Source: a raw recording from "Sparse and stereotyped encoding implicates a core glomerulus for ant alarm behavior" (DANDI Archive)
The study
The authors image the antennal lobe, the brain's first smell centre, in living clonal raider ants (Ooceraea biroi) to ask how alarm pheromones are represented across its glomeruli, and how alike this is between individuals. Odours are alarm pheromones, general odorants, or paraffin oil (negative control).

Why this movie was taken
It is one of many single-odour recordings and was not chosen for what it shows. A worker 98-104 days into adulthood receives the alarm pheromone 6-methyl-5-hepten-2-one (0.75%) from 2.3 to 7.3 s. Olfactory sensory neuron axons express GCaMP6s (brighter when calcium rises). Right antennal lobe, two-photon; up is lateral and right anterior, but the picture may be rotated or mirrored. Left: fluorescence, dim planes brightened. Right: rise over the first two volumes, black 0% or less to white +193%; falls are not shown. Both are maximum projections of 8 of 33 planes (35-140 µm deep, 15 µm apart), so depth is lost. 40 volumes, about 1.2 s apart, 0 to 47.18 s; 0.385 µm per pixel. Sideways movement was corrected; depth drift and bleaching were not, and movement can cause speckle, patches or bright edges at right.

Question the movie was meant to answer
Does calcium in the sensory axons change around the odour, and if so when and where?

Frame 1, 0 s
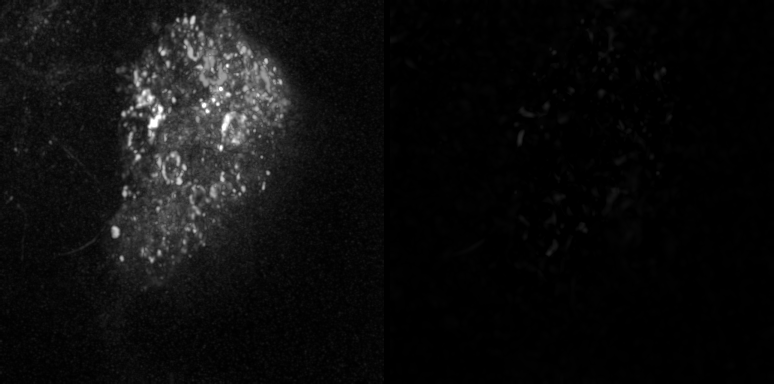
The antennal lobe is at rest, about two seconds before the alarm pheromone arrives. Olfactory sensory neurons in the antenna send their axons into this lobe. In insects generally, neurons sharing a receptor converge on the same glomerulus, where they synapse onto projection neurons and local interneurons; ants have several hundred glomeruli. When an odorant binds, the receptor channels open and the neuron fires; spikes reaching the axon terminals open calcium channels, driving transmitter release. GCaMP6s reports that presynaptic calcium, so the experiment asks which glomeruli 6-methyl-5-hepten-2-one recruits, and for how long.

Labelled axons fill the lobe, and the tissue beside it carries only a few faint fibres. Several ring-like outlines probably mark glomeruli whose axon terminals form a shell around a dimmer core, though stacked planes overlap here. The brightest clumps and puncta need not be active: dense axon bundles, strong expression or high resting calcium would all look alike, and some puncta could be autofluorescent.

The rise map shows only faint scattered flecks along these bright structures. Since this volume helps define the baseline, it must be near zero; the flecks fit noise or slight movement, with no glomerulus clearly active. Spontaneous firing cannot be excluded.

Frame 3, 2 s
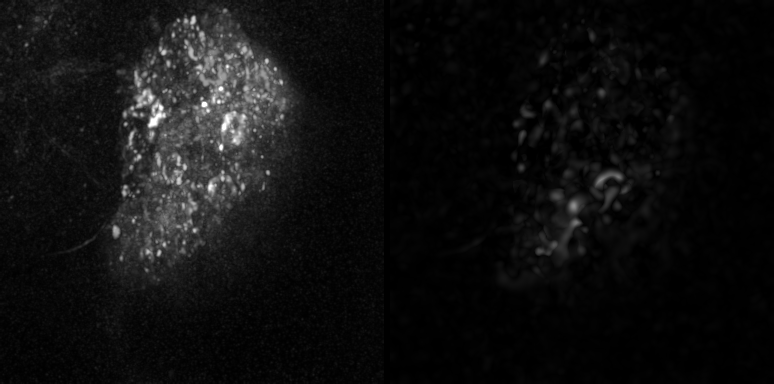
A few axon terminals may be starting to respond as the alarm pheromone valve opens, but this volume cannot settle it. After a quiet second volume, which also sets the baseline, calcium appears to rise in a curved band, a compact spot beside it and a branching streak, all in the narrower, probably medial, half of the lobe. The curved band could be one side of a glomerular shell, where receptor axons terminate. If real, this would be very fast: odour onset falls around the start of this volume, leaving about a second for odour delivery, spiking and GCaMP6s to brighten.

Movement in depth is a serious alternative. Weaker flecks rise throughout the lobe, a ring-like glomerulus loses its clear outline, and a fibre outside the lobe is clearer than one volume ago, as if different tissue had entered the sampled planes. Odour-driven calcium should persist or grow in the same glomeruli; a shift should mostly follow structural edges.

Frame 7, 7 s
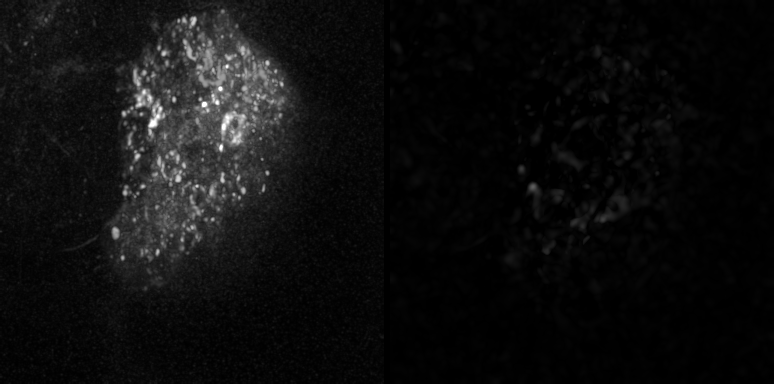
The sensory axons show no convincing glomerular calcium response over nearly the whole alarm pheromone pulse. The curved band and compact spot suspected earlier all but vanish within one volume, return more weakly at about 6 s and are gone again by 7 s, so I now read the 2 s rise mainly as movement. Continuously driven terminals should stay bright, because GCaMP6s decays slowly and would smooth over brief pauses in firing. The fibre outside the lobe also strengthens in the rise map at 2 and 6 s and fades at 7 s, as if breathing or muscle contractions were shifting the brain through the sampled planes.

One punctum inside the lobe, on that fibre's side, behaves differently. It starts to brighten at 4 s and holds at about 1.7 to 1.9 times its starting brightness from 5 to 7 s, while the fibre comes and goes. It could be a few driven terminals, but it is far smaller than a glomerulus, and a bright structure drifting into a sampled plane would look the same, so it remains only a candidate.

A later response is still possible: in another ant given a strong dose of a related alarm pheromone, whole glomeruli only began to brighten at about 6 s. Responsive glomeruli could also lie between the planes shown.

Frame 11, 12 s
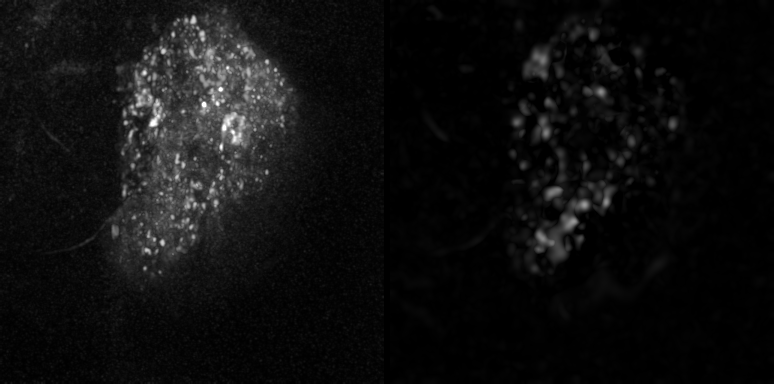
The lobe appears to be moving through the sampled planes after the pheromone ends, and any calcium change in the sensory axons is hidden beneath that movement. Scattered puncta and a chain of spots in the narrower half rise at about 10 s, weaken at 11 s and return more strongly and widely at 12 s. A drop and rebound within single volumes is hard to explain by slowly decaying GCaMP6s, but easy if tissue shifts in depth and partly returns.

The anatomy agrees: by 12 s a ring-like glomerulus in the lobe's middle has lost its outline and the bright spot where the outside fibre meets the lobe has dimmed by more than a third, while a second fibre outside the lobe has come into view. Inhibition could dim terminals, but would not reveal a new fibre.

A delayed or offset response in the narrower half remains possible. The candidate punctum near the outside fibre declines slowly, from about 1.9 times its starting brightness at 7 s to about 1.3 times at 12 s. Clearing calcium would decline like that, but so would a structure drifting slowly out of the sampled planes.

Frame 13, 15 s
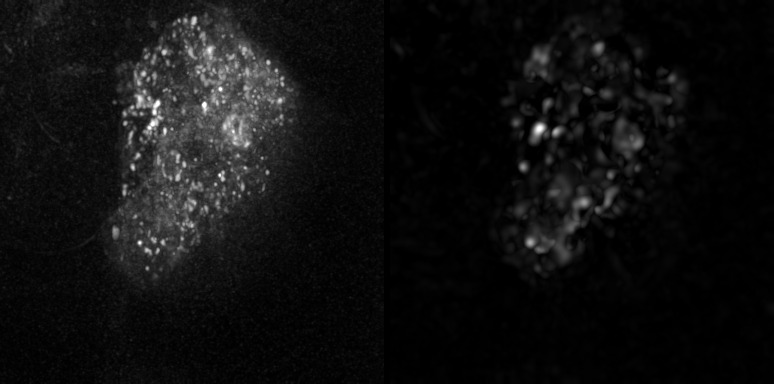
The sensory axons still show no clear odour-locked calcium response; nearly 8 s after the pheromone ended, the lobe is probably still shifting in depth. At 13 s many puncta weaken while the outside fibre and the place where it enters the lobe rise; by 15 s that fibre has faded and a compact spot near the lobe's fibre-side edge has brightened sharply. Such opposite swings within single volumes fit tissue moving in and out of the sampled planes.

The most response-like change is in a ring-shaped glomerulus on the opposite side: a rounded, glomerulus-sized rise appears faintly at 13 s and fills in by 15 s. Late or spontaneous calcium could do this, but its bright rim dims as its core fills, as if the planes now cut it at another level.

The chain in the narrower half holds its place throughout, so it is steadier than I implied at 12 s. Lasting drift or a slow response could explain that.

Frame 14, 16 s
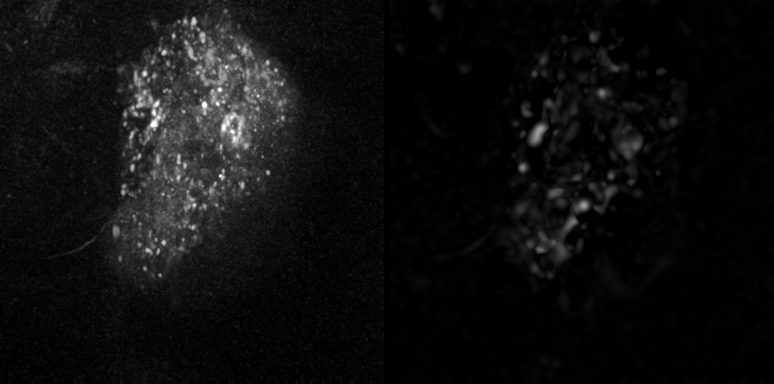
The lobe probably shifts partway back toward its starting depth, with still no clear odour-locked calcium response in the sensory axons about 9 s after the pheromone ended. The outside fibre returns sharply within one volume, while scattered rises weaken across the lobe and a patch near its broad end largely disappears. On the fibre-side edge, the compact spot dims and stretches and its neighbour nearly vanishes. Calcium clearance could dim terminals, but would not bring a fibre back into view.

The ring-shaped glomerulus follows the same shift. Its bright rim is distinct again as the rounded rise inside it weakens by about a third. Taken as a whole, the glomerulus is slightly brighter now than at 15 s, when its core looked most filled. Terminals filling with calcium should have made the whole glomerulus brightest at 15 s, so a different section through the same structure fits better. The remaining rise could be an incomplete return in depth, or weak slow calcium.

The chain in the narrower half also holds its place, favouring lasting displacement or slow calcium over random flicker.

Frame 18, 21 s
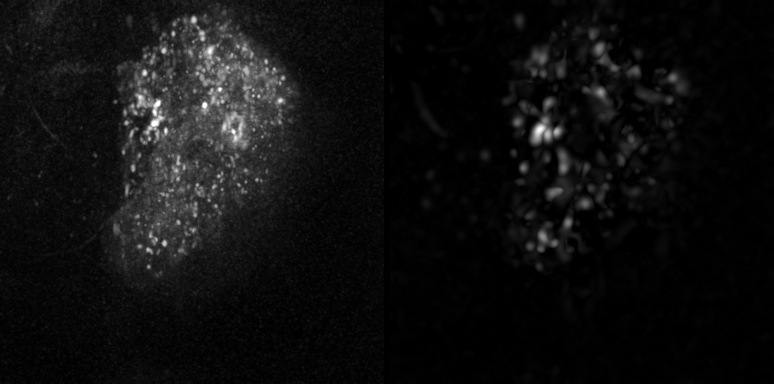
The lobe probably swings between depths while also drifting steadily away from its starting level, and the sensory axons still show no clear odour-locked calcium response almost 14 s after the pheromone ended. The first outside fibre is clear at 16, 17 and 19 s but faint at 18 and 21 s, whereas the second is clearest at 17, 18 and 21 s. Two small spots beside the compact fibre-side spot come and go with the second fibre, so they probably mark tissue entering the sampled planes. At 21 s scattered rises spread through the lobe while the ring-like glomerulus in its middle loses its outline, much as at 12 s. The bright spot where the first fibre meets the lobe has fallen stepwise to about half its starting brightness, far more than the lobe as a whole, so bleaching alone cannot explain the loss.

The rounded rise in the other ring-shaped glomerulus strengthens at 17 s, weakens at 18 s, partly recovers at 19 s and weakens again by 21 s. This roughly follows the first fibre, again favouring displacement over calcium.

The compact spot itself persists through both positions, leaving slow calcium or lasting displacement possible.

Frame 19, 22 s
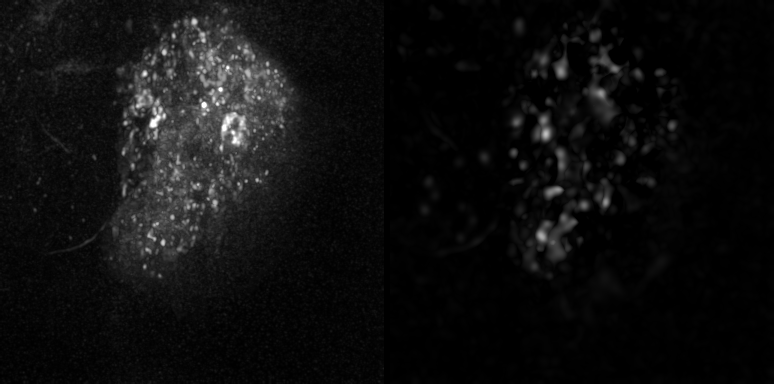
The lobe probably swings in depth again, with still no clear odour-locked calcium response in the sensory axons about 15 s after the alarm pheromone ended. The first outside fibre reappears where it meets the lobe as the second weakens, and the ring-shaped glomerulus away from the fibres regains a sharp bright rim and dark core. The ring-like glomerulus in the middle does not recover its outline, so the tissue has not returned to its starting level.

At the fibre-side edge the compact spot drops to about a third of its rise within one volume, and the spot on its inner side nearly vanishes. The small spot between them stays bright and is now the strongest of the three. Adjacent structures behaving so differently within about a second fit a change of plane better than calcium clearing from one group of axons.

The chain in the narrower half mostly holds its place, so lasting displacement or slow calcium remains possible there. A soft, roughly glomerulus-sized rise between the central ring and the broad end strengthens slightly, and a larger patch spreads near the narrow end. Terminals could be active in either place, but both change together with the shift, so neither is good evidence of calcium.

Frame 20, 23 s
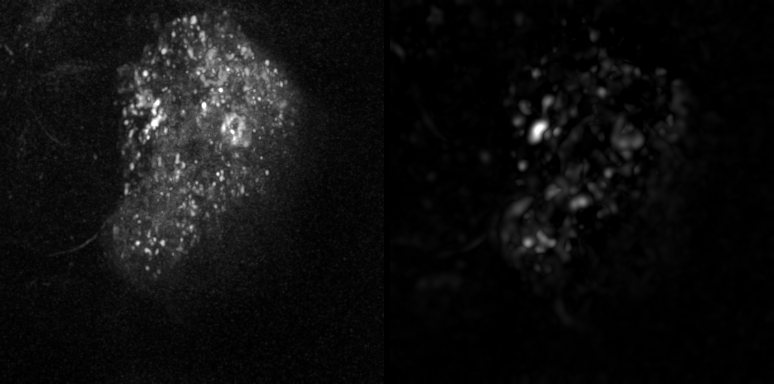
The lobe has probably shifted to yet another depth, and about 16 s after the alarm pheromone ended the sensory axons still show no clear odour-locked response. On the fibre-side edge, the compact spot that collapsed at 22 s returns in the same place as the strongest rise in the lobe, while the small spot that outshone it fades. This site probably holds several adjacent axon structures that take turns entering the sampled planes. A spontaneous calcium burst in the compact spot's axons remains possible, but needs to persist to be convincing.

The ring-shaped glomerulus on the side away from the fibres loses its bright rim as its core fills, with a rounded rise there, repeating its change at 15 s. Meanwhile the soft rise toward the broad end vanishes, and the narrow-end patch breaks up as a faint crescent follows the lobe's border. A rise tracing that boundary fits displacement better than firing terminals.

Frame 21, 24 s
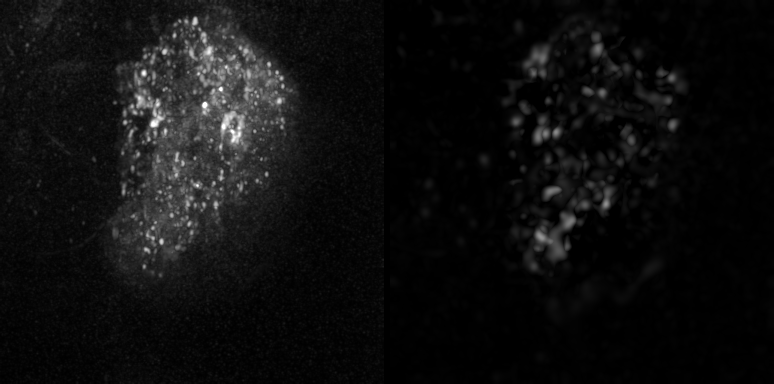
The lobe has probably moved to another depth, and about 17 s after the alarm pheromone ended the sensory axons show no clear odour-locked calcium response. The compact fibre-side spot that flared at 23 s fails the persistence test: within one volume it falls to about a third of that rise, as it did at 22 s, and now sits among separate small spots of similar strength. A brief calcium burst can fade substantially in a second, so the fall alone does not exclude calcium.

The wider pattern favours movement. As that spot dims, the first outside fibre fades and the border crescent disappears, while new rises appear at the broad end. The ring-shaped glomerulus away from the fibres regains its bright rim and dark core as its rounded rise shrinks to fragments, reversing its change at 23 s.

Rises persist toward the narrow end but change shape, now forming a branched patch, so lasting displacement or slow calcium remains unresolved there.

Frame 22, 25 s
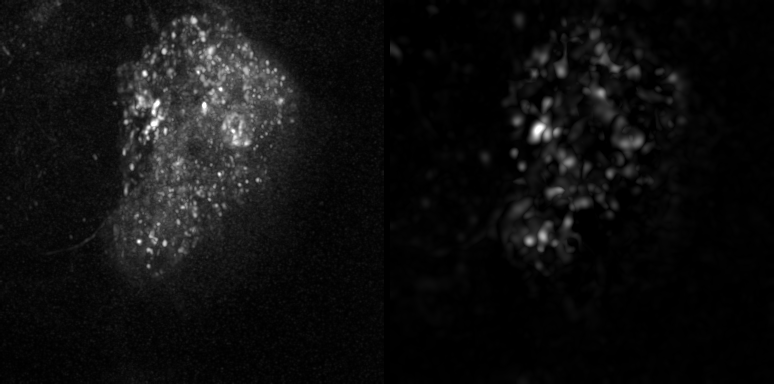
The lobe has probably swung back toward its depth at 23 s. About 18 s after the alarm pheromone ended, the sensory axons still show no clear odour-locked calcium response. Several changes from two volumes ago return together: the fibre-side cluster flares to the strongest rise in the lobe, the first outside fibre sharpens, and a faint crescent reappears along the border near the narrow end. The ring-shaped glomerulus away from the fibres regains a rounded rise as its bright rim softens, while the branched narrow-end patch breaks into separate spots.

I was too firm earlier that calcium could not bring a fibre into view, since an axon carrying GCaMP6s could brighten when active. Synchronous spontaneous bursts are therefore possible, but would not readily dim a glomerulus's rim as its core fills. Rhythmic body movement, sampled only every 1.2 s, explains the alternation better. An elongated rise in the narrower half persists through the swing, so slow calcium or lasting displacement remains open there.

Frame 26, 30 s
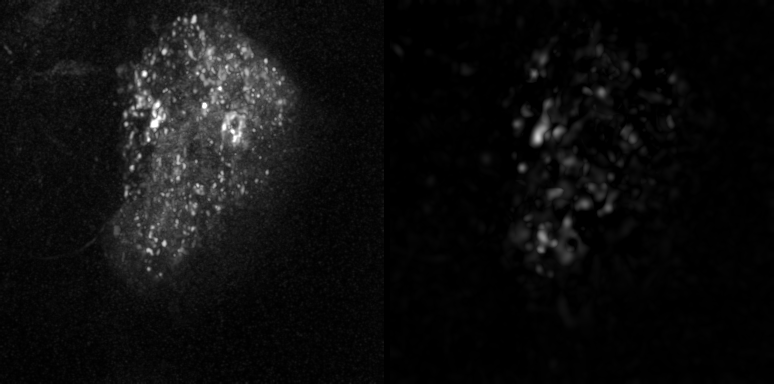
The lobe probably settles near one depth from 25 to 29 s, then shifts again by 30 s, with still no clear odour-locked calcium response in the sensory axons almost 23 s after the alarm pheromone ended. For four volumes the fibre-side cluster stays the strongest rise and the ring-shaped glomerulus away from the fibres keeps its rounded rise. Within one volume both then drop: the cluster shrinks to a weaker, elongated rise, and the glomerulus keeps only fragments as its bright rim and dark core sharpen.

The cluster now passes the persistence test I set at 23 s, so sustained spontaneous calcium is harder to dismiss there. Its fall alongside weakening rises across the lobe, with the rim sharpening, still favours movement. This steady spell weakens my 25 s suggestion of a regular rhythm; irregular posture or muscle shifts fit better. A short curved rise in the narrower half dims but survives, so it remains unresolved.

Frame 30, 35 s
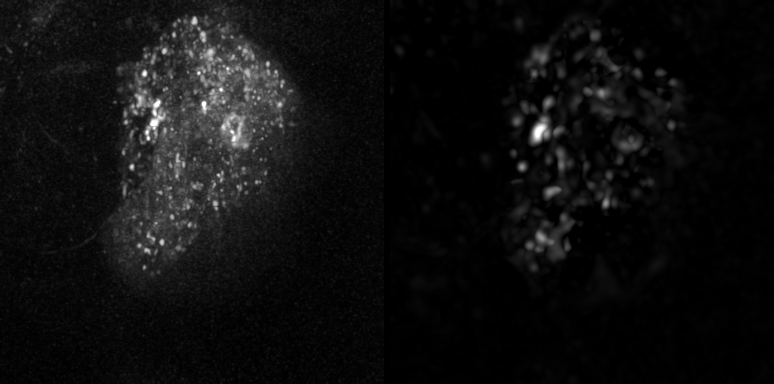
The lobe probably resumes its irregular shifts in depth, and almost 28 s after the alarm pheromone ended the sensory axons still show no clear odour-locked calcium response. The fibre-side cluster brightens through 31 and 33 s, collapses at 34 s and flares again at 35 s. The ring-shaped glomerulus away from the fibres gains a partial arc of rise at 33 s, loses it at 34 s and shows a rounded rise at 35 s, again as its bright rim dims.

The two are less tightly coupled than I implied at 30 s: at 31 s the cluster recovers while the glomerulus keeps only fragments. Tilting, or movement partway through a volume that samples different depths at different moments, could separate them, but so could spontaneous calcium in the cluster's axons.

The brightest spot of the chain in the narrower half, first raised at 10 s and strong from 12 to 19 s, has now faded to less than a third of that rise. A response beginning just after the odour and clearing over about 20 s would look like this, but so would gradual drift past the sampled planes. The short curved rise beside it holds its place, so lasting displacement or slow calcium remains open there.

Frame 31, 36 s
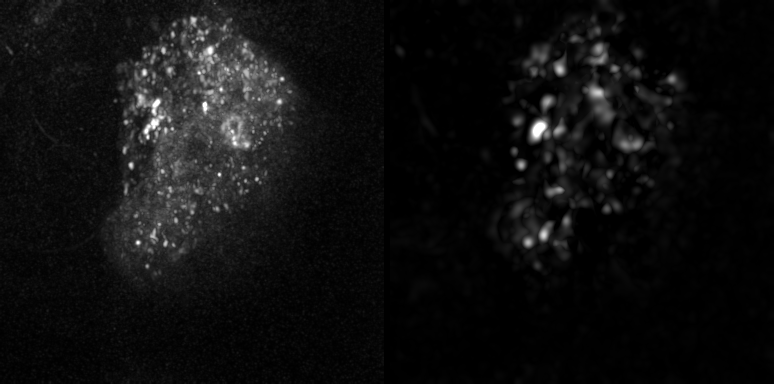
The lobe probably shifts slightly in depth or tilts, and about 29 s after the alarm pheromone ended the sensory axons still show no clear odour-locked calcium response. The fibre-side cluster stays the strongest rise and brightens a little. The ring-shaped glomerulus away from the fibres also keeps its rise, now concentrated in a crescent on its narrow-end side.

Elsewhere the pattern rearranges: new compact rises appear toward the broad end, while the narrow-end patch breaks into separate spots and faint arcs follow the lobe's border, much as at 23 and 25 s. The outside fibre near the narrow end fades too. Together these fit tissue displacement better than coordinated firing, although spontaneous calcium in the cluster or the crescent of terminals cannot be excluded.

The short curved rise in the narrower half holds its place but dims and becomes two-lobed. That shape change slightly favours displacement over slow calcium, without settling it.

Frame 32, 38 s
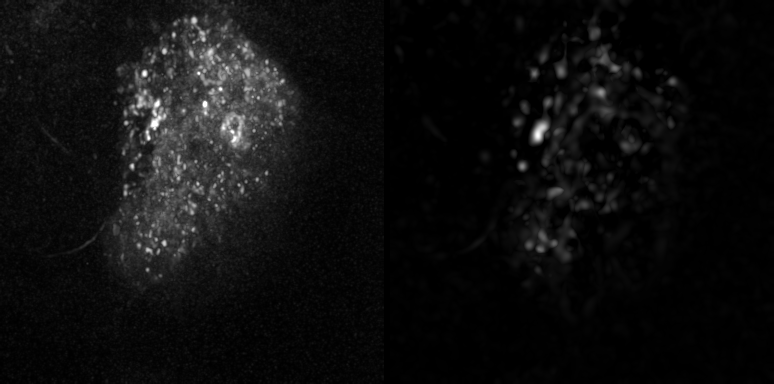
The lobe probably swings back toward another depth, and about 30 s after the alarm pheromone ended the sensory axons still show no clear odour-locked calcium response. The ring-shaped glomerulus away from the fibres loses most of its crescent of rise just as its bright rim and dark core sharpen, the same pairing seen at 24 and 30 s. The outside fibre near the narrow end returns while compact rises weaken across much of the lobe and the border arcs disappear. Faint branching bands now cross the middle, probably following axon bundles or the edges of glomeruli rather than filling whole glomeruli as driven terminals should.

The fibre-side cluster dims and lengthens but remains the strongest rise, so it follows this shift only partly; spontaneous calcium there stays possible. The short curved rise in the narrower half dims a little and becomes a single lobe again. That quick reversal makes its two-lobed shape at 36 s weak evidence about slow calcium either way.

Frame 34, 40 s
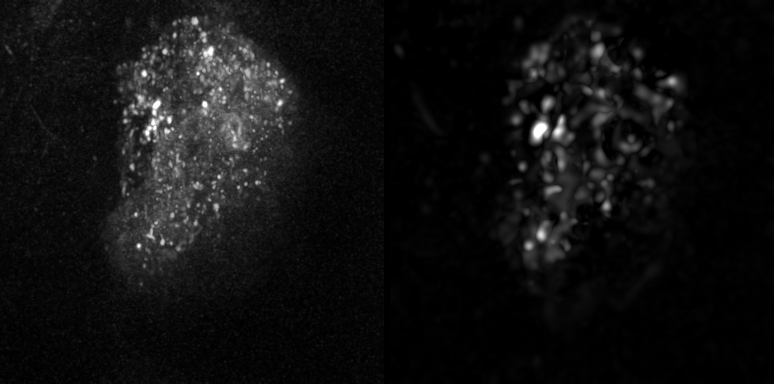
The lobe probably holds nearly still until 39 s, then makes one of its larger shifts in depth by 40 s. About 32 s after the alarm pheromone ended, the sensory axons still show no clear odour-locked calcium response. Within that one volume, the outside fibre near the narrow end disappears, scattered rises spread through most of the lobe, and the ring-shaped glomerulus away from the fibres loses its bright rim as a small core spot and a crescent of rise strengthen inside it. Firing terminals could brighten together, but would not readily dim a rim or hide a fibre.

The fibre-side cluster flares again and a separate rise appears beside it, deeper inside the lobe. Adjacent axon structures entering the sampled planes would do this; a spontaneous burst remains possible, especially if the new rise persists. The short curved rise in the narrower half keeps its place and shape even through this large shift, so slow calcium or lasting displacement stays open there.

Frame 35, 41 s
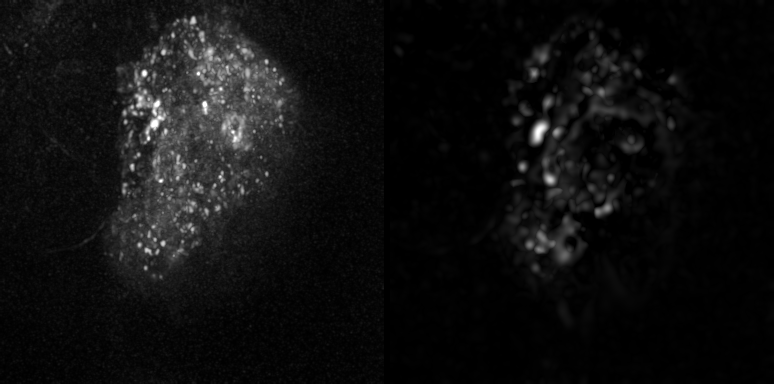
The lobe probably swings back from its large shift at 40 s, and almost 34 s after the alarm pheromone ended the sensory axons still show no clear odour-locked calcium response. The outside fibre near the narrow end returns, scattered rises weaken across the broad end, and the ring-shaped glomerulus away from the fibres regains its bright rim as its core spot and crescent dim. The return is incomplete or tilted: faint bands now arch around the middle of the lobe, probably along axon bundles or glomerular borders, and a paired rise appears on the middle's narrow-end side.

The rise that appeared beside the fibre-side cluster shrinks to a small spot, weakening the case for a sustained burst there. The cluster lengthens but stays strongest, so spontaneous calcium remains possible. The short curved rise in the narrower half dims as a spot beside it brightens. Adjacent axon structures swapping through the sampled planes would explain this, making slow calcium somewhat less likely there.

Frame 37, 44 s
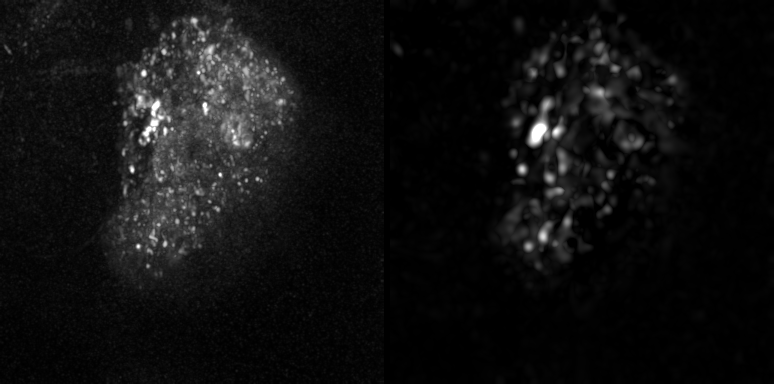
The lobe probably keeps shifting in depth, and about 36 s after the alarm pheromone ended the sensory axons still show no clear odour-locked calcium response. The outside fibre near the narrow end sharpens at 42 s and fades by 44 s, while the ring-like glomerulus in the middle, already reduced to a beaded remnant, loses most of that at 42 s and does not regain it. The bands arching around the middle mostly vanish within one volume, fitting glomerular borders leaving the sampled planes. By 44 s the ring-shaped glomerulus away from the fibres softens its rim as its rounded rise fills in, the familiar pairing.

The fibre-side cluster brightens through both volumes, even as the fibre comes and goes, so spontaneous calcium remains possible there. It now appears as a chain of separate bright beads, supporting several adjacent axon structures. A soft rise toward the broad end appears at 42 s and persists; terminals could be active there, but it emerges along with the shift, so it is weak evidence.

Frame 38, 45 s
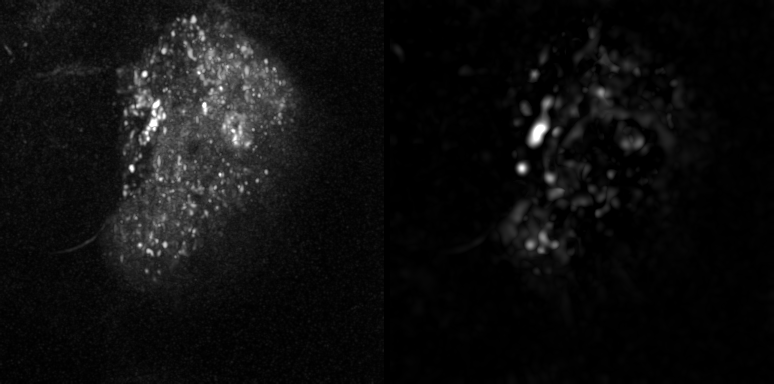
The lobe probably swings back toward its depth at 41 s, and about 37 s after the alarm pheromone ended the sensory axons still show no clear odour-locked calcium response. The outside fibre near the narrow end comes back into view, scattered rises weaken across the lobe, and the ring-shaped glomerulus away from the fibres sharpens its rim as its rounded rise dims. The bands arching around the middle return as they were at 41 s. A pattern that vanishes and reforms along the same arcs fits bundles or glomerular borders re-entering the sampled planes better than new firing.

The soft rise toward the broad end, which I said persisted at 44 s, shrinks to a small spot, so it was probably displacement too. The spot on the inner side of the fibre-side cluster also dims to less than half, yet the cluster and an isolated spot toward the narrow end stay bright. Their steadiness allows slow spontaneous calcium, but lasting displacement of bright axon structures would look the same.

